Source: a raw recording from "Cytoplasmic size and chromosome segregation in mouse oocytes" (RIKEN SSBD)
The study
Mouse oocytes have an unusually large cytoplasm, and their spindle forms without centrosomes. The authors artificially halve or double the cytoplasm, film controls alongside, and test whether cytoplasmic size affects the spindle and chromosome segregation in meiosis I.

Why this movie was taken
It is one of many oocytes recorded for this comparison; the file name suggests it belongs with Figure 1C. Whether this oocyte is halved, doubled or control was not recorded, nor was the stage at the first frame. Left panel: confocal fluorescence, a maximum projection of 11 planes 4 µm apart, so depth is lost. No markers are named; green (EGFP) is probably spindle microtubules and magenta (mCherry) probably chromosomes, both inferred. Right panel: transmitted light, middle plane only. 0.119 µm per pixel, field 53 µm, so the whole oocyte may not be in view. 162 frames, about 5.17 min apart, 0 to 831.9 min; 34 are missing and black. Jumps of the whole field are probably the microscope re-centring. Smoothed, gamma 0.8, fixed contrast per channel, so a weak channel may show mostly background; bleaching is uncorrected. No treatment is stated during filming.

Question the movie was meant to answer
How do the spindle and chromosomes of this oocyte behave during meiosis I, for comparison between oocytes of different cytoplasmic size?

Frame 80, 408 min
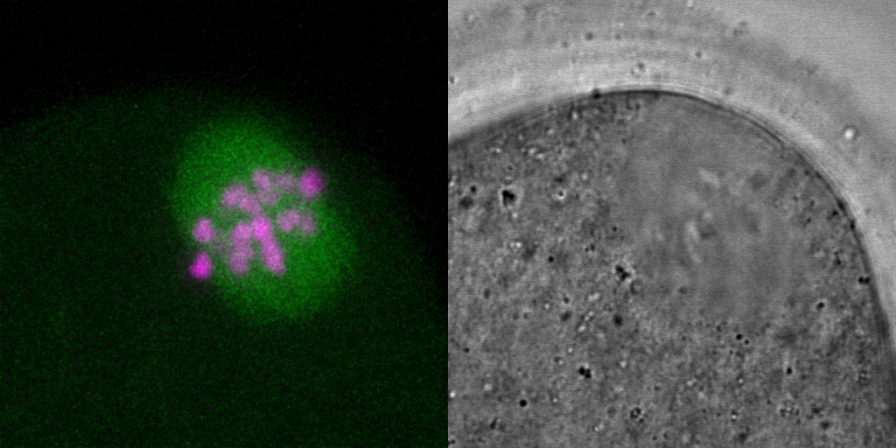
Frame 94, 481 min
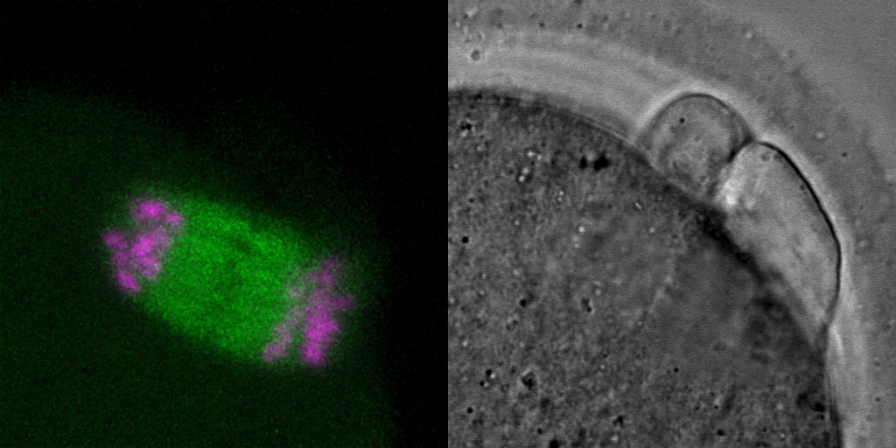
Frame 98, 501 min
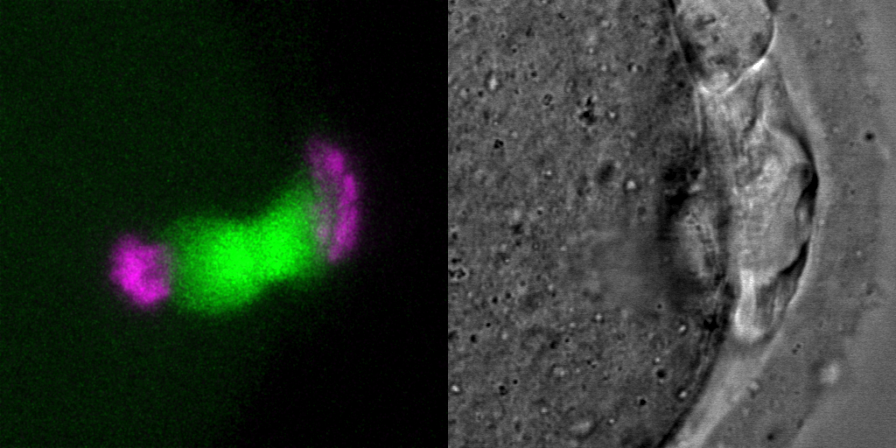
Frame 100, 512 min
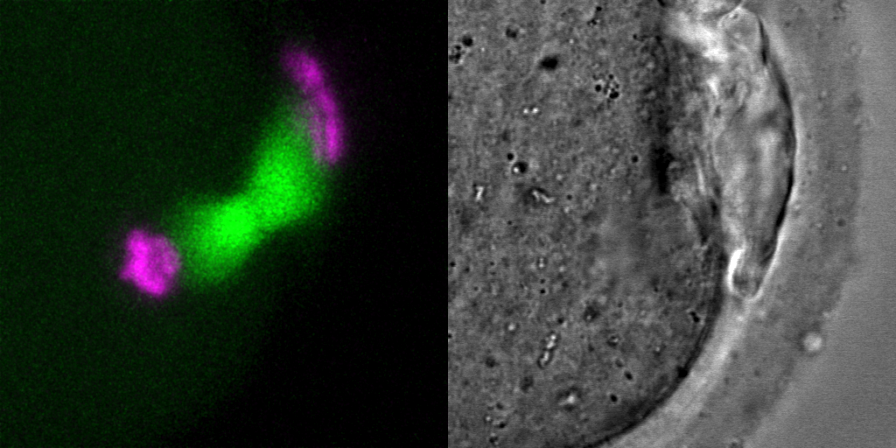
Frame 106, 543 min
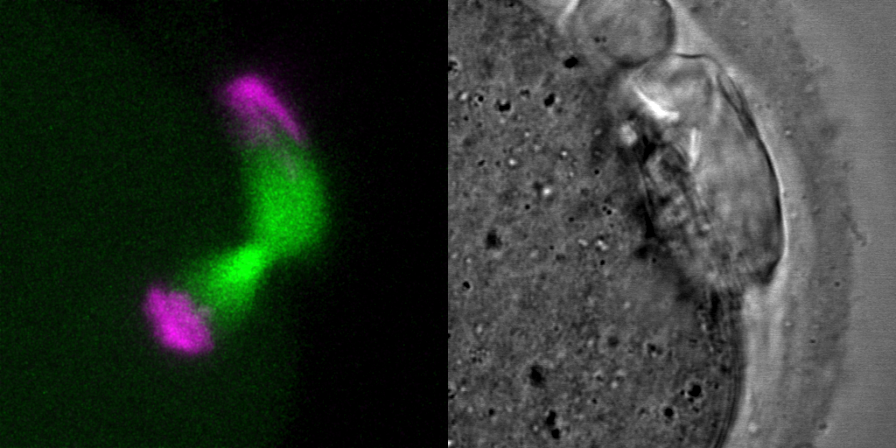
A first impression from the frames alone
Anaphase I starts with the spindle parallel to the cortex, and the cortex bulges over both sets before one wins. Seen: at 475 min the spindle lies along the cortex, which indents over the midzone and bulges over each set. By 481 min the bulges are unequal, and by 496 min the spindle is nearly perpendicular to the cortex with one set expelled. Known: meiosis I spindles usually approach the cortex pole-first, and this geometry is better described for anaphase II (PMC8448345). Inference: the late turn, within about 20 min, chooses which set is discarded by symmetry breaking after segregation has begun. Earlier tilt or slight pole asymmetry could have pre-biased the choice.

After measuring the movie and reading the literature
Egg's first division starts sideways, then turns
In two of four filmed mouse oocytes (the other two could not be read), the first meiotic division began with the spindle lying along the cell edge and with two bulges beside the separating chromosomes, and 20–25 minutes later the spindle had swung round and one set was pushed out; whether the turn decides which set is lost was not tested.

What could not be tested comes first. This copy is a projection, so 3D tilt and 3D distance to the cortex are unknown; there is no RhoA or Cdc42 probe; size class is not recorded; and two clear oocytes cannot show what decides which chromosomes are lost.

What is seen, in 2 of 4 oocytes: meiosis I anaphase with the spindle near-parallel to the cortex, an indentation over the midzone, two bulges, and a turn towards perpendicular within about 21–25 min. In the main movie the spindle axis became parallel in the last metaphase frames (22° at frame 80, 0° at 91). The onset frame is black. At frame 93 the axis joining the sets was 0–1° to the cortex by two methods; it was 16–23° at 94, 63–69° at 96 and 86–88° at 97. In 2014_1_31_L5 it was 5–7° for two frames and 71–76° by frame 97, with two large bulges. In the other two oocytes the sets overlap in projection, and one first shows what looks like a single flap.

Against the reading: the second bulge in the main movie is beside the retained set only at frame 93, then sits by the midzone and persists as a bleb, so nonspecific blebbing remains possible. The angle falls back to 42–56° after frame 97, where the fit is poor and the spindle bends. Projection could flatter a parallel angle; a steady 25 µm spindle length and a middle-plane furrow make a steep tilt unlikely.

Does the turn choose the loser? Cannot tell. At first sight of anaphase the sets were equally deep in the main movie (10.1, 10.3 µm), and in L5 their order swapped between two frames. Differences of about 2 µm in projection carry no weight.

In print, the nearest opened paper describes this choreography in anaphase II (PMC8448345). For meiosis I, PMC6168559 reports protrusion around a leading pole, quantified only in spindles that kept their orientation, and notes a conflicting report, Elbaz 2010, of a parallel spindle rotating 90° (Elbaz not opened). PMC3690527 found active Cdc42 over one set in meiosis I but two protrusions in meiosis II, so mechanism should not simply be carried over. The source paper's full text was unavailable.

Verdict: the geometry is real and repeats once; it is a new case of a known kind. What may be new is two bulges in meiosis I. Next: raw z-stacks at one-minute intervals by size class, asking whether the nearer set at onset predicts the expelled one.

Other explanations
1. Projection: the spindle is steeply inclined to the nearest cortex above or below. About 10%. Against: spindle length about 25 µm and middle-plane furrow at the same place. Not excluded without the z-stack.
2. Outcome set before anaphase by tilt, pole asymmetry or local cortex; the turn only executes it. About 45% against stochastic late choice; no test here separates them. The spindle was already turning slowly before anaphase.
3. Second bulge is nonspecific blebbing, for example of a manipulated or soft cortex, rather than chromosome-linked. About 25%. For: it persists as a bleb away from the retained set. Against: one bulge on each side of the furrow at frame 93, and again in L5.
4. Side-on arrival comes from altered cytoplasmic size or handling. Not testable: class not recorded.
5. Whole-oocyte rotation or re-centring. Unlikely, about 3%: angle is measured to the local cortex.

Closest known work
Nearest opened: PMC8448345 (passages). Anaphase II, mouse: midzone invagination, two protrusions over the two DNA clusters, rotation, collapse of one protrusion, choice argued stochastic. Same choreography; meiosis II only.
PMC6168559 (opened). Meiosis I: protrusion begins only after anaphase onset (20 of 20) and envelops the leading pole; only spindles keeping the same orientation were quantified. It says opinions conflict, citing Elbaz 2010 (not opened; not found) for a parallel meiosis I spindle that rotates 90° after anaphase, and Sharif 2015 (not opened) for perpendicular. So parallel-then-rotate in meiosis I is already in print, known to me second-hand.
PMC3690527 (opened). Active Cdc42 over one set at early first polar body protrusion but over two protrusions in anaphase II; first polar body can form without the Cdc42/N-WASP pathway. This counts against simply transferring the meiosis II mechanism.
PMC3179692 (opened, passages). Meiosis II; protrusion plus unilateral furrow rotates the spindle.
PMC7341875, PMC3256179, PMC6063951 (opened, passages): no matching description in the passages read.
Left as new: two bulges during a meiosis I turn, in 2 oocytes, not found described; Elbaz 2010 could already show it.

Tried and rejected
Set axis before frame 93 (and L5 before 92) discarded: two-cluster splitting of a metaphase plate returns the plate axis (56–90°), so the spindle long axis was used. Late circle fits are distorted by the polar body, so values after frame 97 are reported but not relied on. Angles in L3 and L48 are scattered (L3: 13, 34, 39, 56, 56, 44, 61, 26, 1°; L48: 42, 65, 64, 72, 13, 13°) because the sets overlap, and are not used for or against. L5 absolute depths are not relied on because the fitted edge lies outside the membrane. Whole-oocyte turning rejected by measuring to local cortex. A last search was refused at the limit.

